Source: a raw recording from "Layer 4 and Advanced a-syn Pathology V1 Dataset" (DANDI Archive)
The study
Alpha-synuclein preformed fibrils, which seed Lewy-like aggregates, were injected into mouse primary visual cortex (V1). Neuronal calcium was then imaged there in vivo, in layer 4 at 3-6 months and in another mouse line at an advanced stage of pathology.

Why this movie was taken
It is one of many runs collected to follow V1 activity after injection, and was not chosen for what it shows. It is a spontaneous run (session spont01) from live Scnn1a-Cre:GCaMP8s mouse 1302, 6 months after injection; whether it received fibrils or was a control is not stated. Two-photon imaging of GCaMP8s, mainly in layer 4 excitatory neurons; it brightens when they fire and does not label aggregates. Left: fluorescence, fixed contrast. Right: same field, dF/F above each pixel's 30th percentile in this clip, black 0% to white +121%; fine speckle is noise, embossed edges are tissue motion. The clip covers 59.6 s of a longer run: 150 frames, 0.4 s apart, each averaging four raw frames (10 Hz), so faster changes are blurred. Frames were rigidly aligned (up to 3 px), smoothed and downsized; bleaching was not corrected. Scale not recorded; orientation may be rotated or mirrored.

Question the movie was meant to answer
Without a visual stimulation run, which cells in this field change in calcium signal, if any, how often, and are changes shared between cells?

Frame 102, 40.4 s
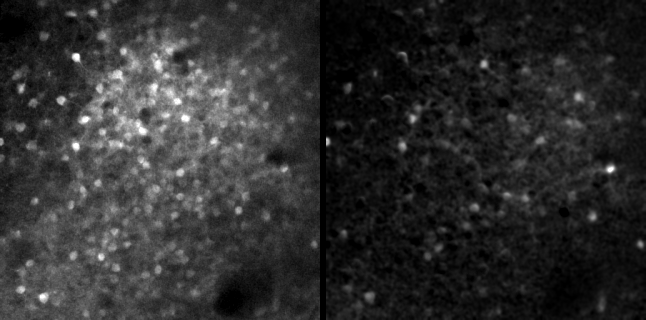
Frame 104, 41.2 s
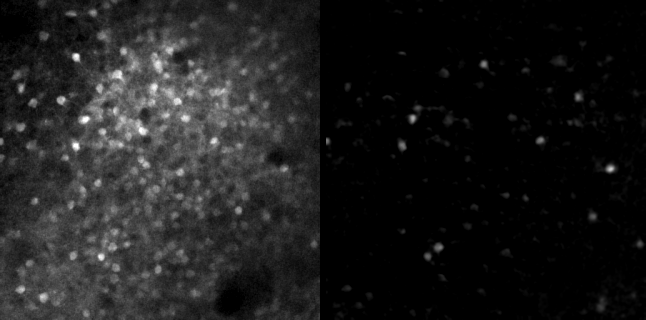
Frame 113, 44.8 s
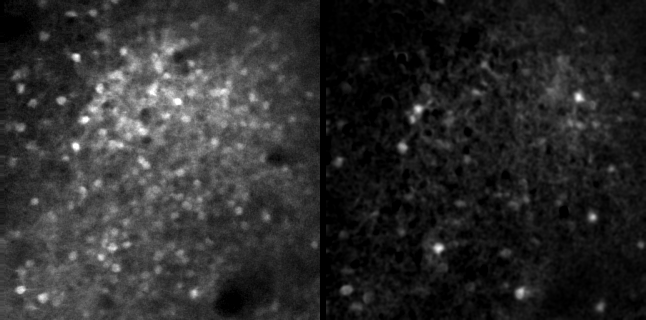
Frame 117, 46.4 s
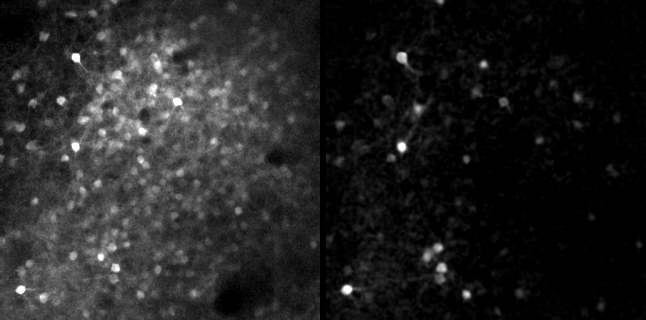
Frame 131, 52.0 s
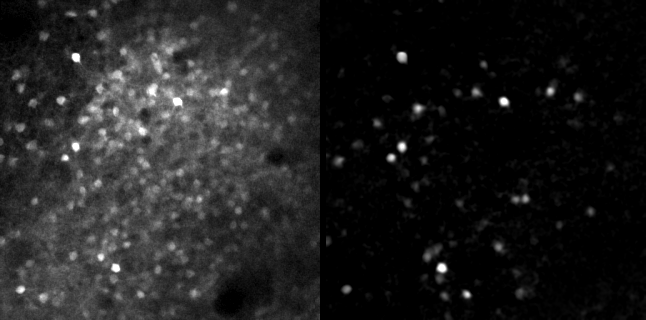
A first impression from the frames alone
A distinct 37-53 s epoch, bracketed by tissue motion, with a different active population: ensemble switch or change of imaged depth. After the smeared frame at 37.2 s, a mid-field soma that was raised as a ring from 0 to about 25 s, then a crescent, sits below baseline (dark at 40.4, 40.8, 44.8 and 52.4 s) and is raised again from 53.6-54.4 s. The corner neuron that fired repeatedly before is mostly absent and returns at 52.4-59 s. In between, border neurons, the curved-process neuron and a cluster dominate, then fade after 53 s. Coordinated disappearance and return across the field, with motion at both ends, fits a lasting small axial or tilt displacement better than the frame-by-frame focus arguments in the notes allow. A behavioural state that also moves the brain would look similar. This affects the bout counts, the 49 s episode and the lull.

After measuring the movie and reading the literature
Active visual-cortex cells changed; focus probably did not
For about 20 seconds of one recording, 59 of 327 measured spots in a mouse's visual cortex were clearly brighter or dimmer than before, and their shapes suggest a change in which cells were active more than a slip of the microscope's focus, although no depth record exists to settle it.

The decisive tests, a z-stack match and a running or pupil record, do not exist for this clip. The cause below is therefore inferred.

What is seen: a different population is active late in the clip. Of 327 ROIs, 59 change by more than 10% (30 up, 29 down), against 22 in a control comparison. The most active cells form a block at about 38-53 s, opposed to earlier activity, and its contrast exceeds all 150 surrogates. The reader was right about this.

The timing differs from the description. Cells change one after another from 24 to 49 s, with no common step at the smeared 37.2 s frame. The end is sharper, with 37-41 ROIs changing at 52.4-53.2 s. Tissue shifts occur near 31-34, 40-43 and 53 s, so movement accompanies the epoch without cleanly bracketing it. The earlier pattern does not simply return: 48% of silenced ROIs recover by half.

Did the depth change? A displaced plane should cut somata differently. The tonic soma loses 55% of its brightness while its half-maximum area stays at 38-40 px, and then recovers. Its black look is the percentile floor. Across 36 unsaturated changing ROIs, 24 keep area and shape, the same share as 37 of 57 ROIs that dimmed before the epoch; blur causing a similar loss leaves 2 of 16. Rising and falling cells are intermixed.

Several measurements point the other way. Background texture falls slightly, to 0.982-0.987 from 0.991-0.992, though other movies reach as low. Falling cells match their own bright shape less well in the epoch than in their earlier dim state (0.908 against 0.974), and 15 of 29 sink over 5% below their earlier floor. Centroids of changing cells move slightly more than in control periods. A small axial shift may therefore be added to the activity; my tests would miss one. As the main cause I give displacement about 12% and activity about 78%.

Change rate follows tissue motion here (r=0.53) and in one of five other movies, not in four. Behaviour is thus plausible but untested. All five other movies co-vary beyond chance, two show a long opposed switch, and none a 20 s one; the same-mouse spontaneous run shows none.

The record is silent and no paper was found. State-dependent V1 activity is known in kind, z-motion is a known confound, smaller for somata, and fibril mice have been studied by whisking state. Injection status is unknown, so nothing follows about pathology. Frames near 31-34, 37.2, 44.8 and 52.4-53.6 s deserve caution in bout counts.

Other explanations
1. Lasting axial or tilt displacement as the main cause: about 12%. For: the five contrary measurements listed above; motion near 31-34 and 52.8-53.6 s. Against: 24 of 36 changing ROIs keep their shape as in ordinary dimming; gradual, staggered onsets and no plane-like sign pattern.
2. Small axial shift added to real activity: about 45%, not exclusive with the main reading. Texture and sub-baseline dimming leave room for it. My shape test could not exclude it: blur of 1.5 px passes 11 of 16, and blur is only a stand-in for a true axial displacement.
3. Display and processing: averaging four raw frames, rigid alignment and the 30th-percentile floor explain smear, rings, crescents and black cells. They cannot make 2-fold changes in the left-panel intensity. The excerpt (60 s of a longer run) limits us to one epoch. Left-panel clipping makes sizes of the curved-process and border cells unusable.
4. Independent slow bouts by chance: below 2% in this clip (150 of 150 surrogates lower).
5. Fibril pathology: cannot tell; injection status unknown.

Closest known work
PMC5030095 (passages opened), nearest for tissue: V1 L2/3 and L4, locomotion effects that differ by cell type and visual context; excitatory cells largely unresponsive in darkness. Same: L4 excitatory cells, state. Differs: running measured; passages read describe no opposed 20 s populations.
PMC8643497 (passages opened), nearest for disease model: striatal PFFs, S1 L2/3, awake; correlations raised during whisking. Differs: area, layer, no such epoch in passages read.
PMC7318612 (passages opened), nearest for the artefact: z-motion in V1 sends synaptic ROIs in opposite directions over 60 s; says somata of about 10 um change relatively little with a few microns. Differs: boutons, z measured.
PMC8376248, PMC10089924 (search abstracts only, a check, not opened): spontaneous V1 ensembles in L2/3; cortical state in V1.
PMC6525101 (recalled lead) could not be opened.
Left as new: only this instance, in one clip of an L4-targeted line.

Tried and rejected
- Whole-image correlation dips in the epoch but is dominated by bright somata.
- First quiet-texture estimate (0.96-0.98 between pre-epoch and epoch in the quiet mask) was lowered partly by bright cells leaking into local normalisation (halos); masking gave 0.982-0.987.
- PCA of ROIs preselected as quiet: ramp from 30 to 44 s, reversal at 52.4 s; fits weak activity or a small shift, so not used.
- 199 ROIs with small steps have peak ratio 1.00, area 1.00, but were selected for small steps, so this is weak evidence.
- Vessel lumen follows mean brightness (r=0.72; CV 1% against 6.5%) and says nothing about depth.
- Claim in the first draft that shape is simply preserved: narrowed after a dimming-matched control.
- First registration script failed, rerun in a check.

